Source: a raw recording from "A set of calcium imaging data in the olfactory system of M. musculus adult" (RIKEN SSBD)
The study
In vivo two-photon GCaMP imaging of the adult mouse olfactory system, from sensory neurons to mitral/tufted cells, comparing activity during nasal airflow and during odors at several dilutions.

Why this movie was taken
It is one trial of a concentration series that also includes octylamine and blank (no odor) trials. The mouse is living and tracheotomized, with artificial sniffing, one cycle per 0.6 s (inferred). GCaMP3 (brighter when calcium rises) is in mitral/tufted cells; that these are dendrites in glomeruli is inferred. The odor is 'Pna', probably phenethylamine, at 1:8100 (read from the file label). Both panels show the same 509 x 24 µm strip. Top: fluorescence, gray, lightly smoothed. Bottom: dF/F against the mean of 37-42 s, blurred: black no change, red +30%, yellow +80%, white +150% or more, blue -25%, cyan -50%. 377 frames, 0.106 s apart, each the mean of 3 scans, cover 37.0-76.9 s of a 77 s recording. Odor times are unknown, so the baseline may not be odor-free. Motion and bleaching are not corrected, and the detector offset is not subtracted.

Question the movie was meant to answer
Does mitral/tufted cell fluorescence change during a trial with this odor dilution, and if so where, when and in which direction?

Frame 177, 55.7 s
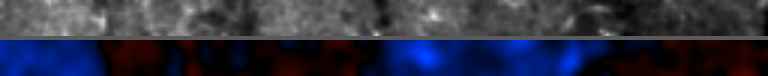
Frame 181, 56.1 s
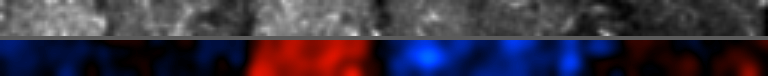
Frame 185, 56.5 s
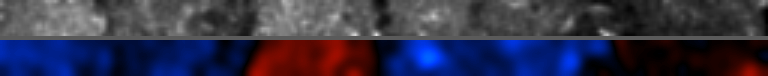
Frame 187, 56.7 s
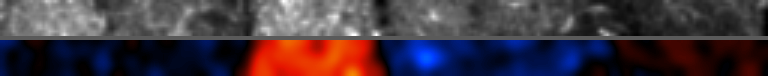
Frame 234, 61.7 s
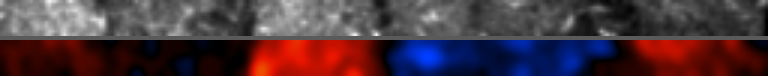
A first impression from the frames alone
Odor-period loss has the same spatial pattern as the floor left when the sniff rhythm stops. In the frames, the dendrites that lose most at 55.7-61.9 s (25-30% at the brightest spot, plus the upper patch and the edge processes) are the same ones that lose most after 71 s (about 35%), and the tuft average of about 10-12% low does not exceed the later floor of about 15%. The rhythm is also halved during the odor period. I infer that the cells lose airflow-driven excitation rather than being pushed below rest. Mitral/tufted suppression is usually read as interneuron inhibition, so much apparent suppression could depend on a baseline that contains airflow drive. Caveat: brighter structures can show larger dF/F because background dilutes them less, so the matching pattern is not decisive alone.

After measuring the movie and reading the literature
Odor dims the dendrites that sniffing keeps bright
In one mouse, three of four odor trials dimmed the same parts of two olfactory-bulb dendrite tufts that later dimmed when rhythmic sniffing stopped, and in one of them the odor alone reached the no-sniff level, but a no-odor trial showed a weaker version and the images cannot say whether input was lost or the cells were inhibited.

The tests that would settle the cause (sensory-axon imaging, GABA block, a sniff pause before odor) cannot be run on these files, and the blank trial partly goes against an odor-specific effect. What is seen follows.

Dendrites in this mouse pulse with every artificial sniff. After about 70 s the pulsing stops in 5 of 5 movies and the two central tufts lie on a flat floor. The first reader noticed that the dendrites dimmed by Pna 1:8100 at 55-62 s are those lowest at this floor, and that the odor does not take them lower. The pixels agree for this movie: the bright spot goes to -21% in odor and -35% without sniffing; the tufts go to -11 and -9%, then -19 and -16%. The loss maps correlate at 0.97, and at 0.74 after removing resting brightness. Yet the same labelled dendrites underlie both maps, so this says little about cause.

Two further measurements say more. Mean loss and rhythm loss go together across 20 region-movie pairs (r=0.97, not independent). And octylamine 1:300 removes the rhythm and takes the tufts to the floor, after which stopping the sniff changes them by +0.4 and +1.7 points, against -7.5 to -15.4 in the other four movies. That occlusion is seen in 1 of 4 odor trials. Partial loss is seen in both Pna trials; octylamine 1:8100 shows only a brief dip.

Against the reading: the blank loses 0.36 and 0.39 of the floor drop with a matching map, close to Pna 1:8100 (0.44 and 0.31), so flow switching or residual odor may explain much of that trial's mean loss. Its rhythm loss is about half as large (0.27 and 0.25 against 0.48 and 0.50), and its spot keeps full rhythm. In octylamine 1:300, 71% of central pixels lie slightly below the later floor (median 0.9%, within floor noise), and a neighboring tuft is still excited then.

The mechanism is untested. A cell silenced by interneurons and one deprived of input reach the same calcium floor, and GCaMP3 sees little below silence. Drift, bleaching, clipping, scan averaging and smoothing do not explain the time courses.

The nearest opened paper, PMC13116878, already says airflow-driven basal activity permits odor-evoked decreases; bulbar inhibition is the common account. Left as new is the comparison with a no-sniff floor and one occlusion. The probable source paper could not be opened. One mouse, one strip, one trial per condition, inferred stimulus times.

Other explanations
1. Lateral or feed-forward inhibition of sniff-driven firing (about 45%, may coexist with input loss). For: another tuft in the strip is strongly excited in all 3 odor trials with central loss; odor suppression of ongoing mitral/tufted activity is established. Against a simple same-strip version: Oca 1:8100 excites the far-right tuft as much as Oca 1:300 (90.7 vs 90.2%), yet the centre only dips for a sniff or two (spot -19%) and then recovers. Drivers outside the strip are not excluded.
2. Brightness or contrast dilution makes the maps match. Partly true: r with resting brightness 0.89-0.91; partial 0.74 remains. But any change in the same labelled dendrites gives the same map, so the map match is weak evidence for mechanism.
3. Flow or pressure change at valve switching, or residual odor in the blank line (about 15% as sole cause; likely a contributor). For: the blank loss, map r 0.92 with the Pna map, rhythm loss 0.27 / 0.25. Against as sole cause: in Pna 1:8100 the far-left tuft's rhythm grows (peak-to-trough 7.8 to 9.7) while the centre loses half; Oca 1:300 loses about three times the blank's fraction.
4. Focus shift or bleaching: unlikely (<3%). Drift 0.1-0.15 px or less in the central strip in all movies, loss reverses at about 62 s in the Pna trials, other tufts move oppositely.
5. Display processing. Each frame averages 3 scans, and the panel is smoothed and enlarged 3x. Sampling (9.4 Hz) is ample for 1.67 Hz. Smoothing inflates map smoothness, hence the shift null; it cannot create the time courses. The excerpt starts at 37 s, so the baseline may not be odor-free.

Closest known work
Nearest opened: PMC13116878 (passages read). Awake mouse glomeruli have basal activity partly driven by airflow; its discussion says this permits graded decreases ('Inhibited-glomeruli'). Same: suppression needs an airflow-supported baseline. Left as new: comparing odor loss with a no-sniff floor in the same dendrites, with occlusion in one trial.
PMC6597857 (passages read): artificial inhalation, GCaMP6f; detecting suppression depends on baseline activity, and it cites Economo 2016 for more suppression at 2 Hz inhalation. Differs: no sniff-stop occlusion in the passages read.
PMC11908152 (passages read): model plus awake imaging of suppressed mitral/tufted glomeruli attributed to intra- and interglomerular inhibition. Supports rival 1.
PMC7378796 (passages read): sniff-locking in receptor neurons, mitral and tufted cells without odor.
PMC3166066 (passages read): lidocaine on the olfactory nerve did not change spontaneous bulb firing or its respiratory pattern; contrary to an input-driven baseline.
Inagaki et al. 2020, Cell Reports (title seen only in a check's reference list; not read): a lead for an input-side cause.

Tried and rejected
- Gray panel without an offset: overstated dF/F (slope 1.48), so calibrated against the color panel.
- Map similarity as decisive: rejected.
- Drift, focus or repeated frames: rejected.
- Global airflow failure during odor: rejected for Pna, as the far-left tuft keeps its rhythm.
- Rhythm loss as a phase-shift artefact (phase moves up to 21 degrees): rejected, a phase-independent peak-to-trough measure agrees.
- Same-strip neighbor excitation as sufficient cause: rejected by Oca 1:8100.
- Strictly 'never below the floor': not supported in Oca 1:300.
- A full-strip registration value of 44 px in Oca 1:300 is a failure caused by the bright far-right tuft; the central strip gives 0.05 px.
- Shift-null p-values are not quoted, as shifts of smooth maps are not independent.

